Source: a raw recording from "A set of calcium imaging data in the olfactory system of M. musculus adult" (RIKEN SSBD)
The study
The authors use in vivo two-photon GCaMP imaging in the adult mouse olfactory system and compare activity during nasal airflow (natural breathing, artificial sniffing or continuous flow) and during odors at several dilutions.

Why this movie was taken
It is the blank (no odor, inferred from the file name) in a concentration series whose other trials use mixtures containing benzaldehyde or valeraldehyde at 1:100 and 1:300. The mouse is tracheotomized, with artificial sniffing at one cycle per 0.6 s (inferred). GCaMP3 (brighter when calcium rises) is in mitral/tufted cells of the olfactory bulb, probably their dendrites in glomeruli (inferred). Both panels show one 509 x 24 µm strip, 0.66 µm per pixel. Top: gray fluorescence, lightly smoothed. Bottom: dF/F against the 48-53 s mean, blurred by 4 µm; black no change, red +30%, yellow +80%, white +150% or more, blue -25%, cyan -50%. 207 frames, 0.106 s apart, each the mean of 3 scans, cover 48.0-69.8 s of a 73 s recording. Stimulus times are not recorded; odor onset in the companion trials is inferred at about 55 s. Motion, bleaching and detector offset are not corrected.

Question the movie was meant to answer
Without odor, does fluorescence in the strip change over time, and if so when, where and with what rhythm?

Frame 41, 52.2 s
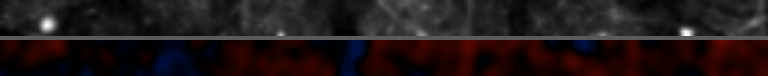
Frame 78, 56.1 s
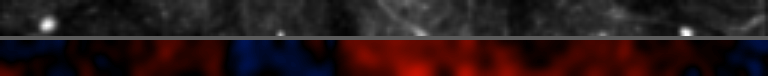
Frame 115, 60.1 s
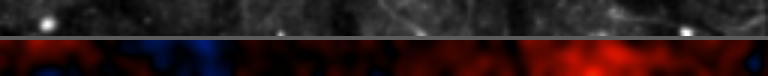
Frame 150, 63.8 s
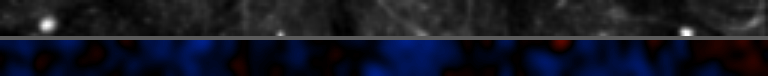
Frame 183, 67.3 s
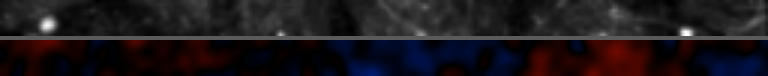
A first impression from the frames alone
Neuropil flanking the active glomerulus dips during the episode and rises after it. Seen: this patch lies mostly below its mean in the sampled frames at 56.0, 56.1, 56.7, 57.3, 57.9, 58.6, 59.1 and 59.7 s, while the active pair is raised at most of these times. It turns positive around 62.3-62.9 s and is clearly positive at 64.2 and 64.7 s, when the middle glomerulus is at its lowest. The notes only called it barely responsive. Known: periglomerular, short-axon and granule circuits can carry inhibition between glomeruli. Inference: lateral suppression during the response and release or rebound afterwards. Sampled frames share similar sniff phases, and slow tilt of the focal plane could also give opposite signs.

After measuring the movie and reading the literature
Neighbour's dip is mostly a sniff-sampling artefact
A patch of mouse olfactory bulb that seemed to go quiet while its neighbours lit up in one odor-free trial was seen mostly at the low point of its regular sniff-driven flicker, and averaged over whole sniffs it shows no dip larger than its ordinary wander.

What cannot be run comes first: there is one blank trial, no calcium-insensitive marker and no drug, so a very small suppression cannot be excluded, and its mechanism cannot be tested.

In this trial two neighbouring glomeruli brighten, +18% (middle) and +49% (right) over 55.8-60 s. The first reader saw a third patch, beyond the dark gap, fall while they rose and rise after they fell, and proposed lateral suppression with rebound.

The low frames are real: 8 of 8 are below zero, mean -4.9%. The slow dip is not. The patch flickers with every artificial sniff (0.599 s, amplitude 6.6%), and the stills were about one sniff apart. Baseline frames at the same phases average -5.2%; 8 of 8 low frames lie within 2 SD of prediction, 4 of them below it. Using all 36 frames of that span, 20 are below zero, the same proportion as in baseline, and the mean is -0.5%. The later high frames average +7.7% where phase predicts +5.1%. All four exceed prediction, but the change of sniff-corrected level, +2.1 to +2.7%, is smaller than the null spread of 3.6%. The reader's own refutation test is met.

The measurement can find suppression. In 4 of 4 odor trials this patch first brightens, then falls to a minimum of -20 to -31% (images of one trial), with flicker near 1% or less at 57.7-64.5 s, against 4.5-5.8% in the blank. Since it follows excitation, it does not replicate the claim. Mixed excited and suppressed glomeruli with odor are already described (PMC11908152); nothing new is left.

Against this reading: the dark gap rises with its neighbours, so scattered light could mask a decrease. Subtracting haze leaves -2 to -5% over four seconds, depending on the region used. A window chosen afterwards gives r = -0.72 with the middle glomerulus (surrogate p = 0.009), against -0.23 overall. The sniff amplitude falls modestly. A 16-column rim drops 6%; it sits on a steep edge and drops again at 68-69.9 s, but fitted shift does not remove it. Null windows overlap, so the spread is approximate.

Projection and 3-scan averaging would not create the pattern; excerpting stills near the sniff period does. Whether the flicker is neural or motion is untested. The source paper could not be found.

Commitment: aliasing plus ordinary wander, about 82%; weak masked suppression about 12%. Averaging repeated blanks over whole sniffs beside a structural marker would settle it.

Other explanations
1. Weak lateral suppression hidden under out-of-focus light. For: -2 to -5% after haze subtraction; the post-hoc r = -0.72; in 4 of 4 odor trials the same patch can fall 20-31%. Against: size depends on which haze region is used; 2-s null SD is 2.1%; sniff flicker persists. The tests needed, repeated blanks, a structural marker and GABA blockers, cannot be run here. About 0.12.

2. Rebound at 62-66 s. For: +1.7 to +1.8%, 4 of 4 late residuals positive. Against: contrast with the episode +2.1 to +2.7% against null SD 3.6%. About 0.04.

3. Motion or focal tilt. For: fitted shift 0.3-0.4 px; the rim change sits on a steep edge and recurs at 68-69.9 s (-4.9%). Against: shift terms do not remove the rim change. Possible contributor to the rim; out-of-plane tilt is untestable without a marker.

4. Bleaching. Against: no steady fall across 48-66 s; only the end drops, -3.7%. Unlikely.

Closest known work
Nearest: PMC11908152 (opened by passages). Awake mice, GCaMP6f: MTC glomeruli excited and suppressed by odor in one field, suppression growing with excitation. Same: the opposite-sign pattern seen here in odor trials. Differs: no blank-trial dip in the passages read. Nothing is left as new, because the blank-trial dip is not confirmed.

PMC6597857 (opened by passages): artificial inhalation, two-photon; suppression linked to clean-air inhalation, mostly in superficial tufted cells (21 of 231; mitral 2 of 89). Differs: cell bodies, locked to each inhalation.

PMC6367436 (opened by passages): optogenetic mapping; strong lateral inhibition sparse, about 5% of surrounding glomeruli, weak inhibition commoner. Same: the proposed mechanism. Differs: electrophysiology with light stimulation.

PMC4219419: opened, no match to the words searched; only the abstract was read.

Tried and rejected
Correlation as evidence of inhibition: -0.72 in one chosen window, -0.23 overall; pre-odor patch-middle r in the other four trials 0.18, 0.07, -0.66, 0.14. The patch was anticorrelated with region L2 before onset in the blank (-0.51), but positively correlated in 3 of 4 other pre-odor periods (0.52, 0.69, 0.63; fourth -0.09), so L2 is not a clean control.

Odor-trial suppression as a replicate: rejected, because it follows direct excitation.

Corrected from my first draft: odor-trial levels were given as -16 to -31%; Val300 is shallower (-9 to -19% from 57.7 to 64.5 s), and its flicker returns strongly after 65 s. A check odor values are unaligned (fields sit 9-11 columns sideways); checks shift the patch 10 columns, aligned image r 0.78-0.92. Two odor trials also sit about 2 px vertically off, not corrected. A check failed on a software argument and was rerun as a check.

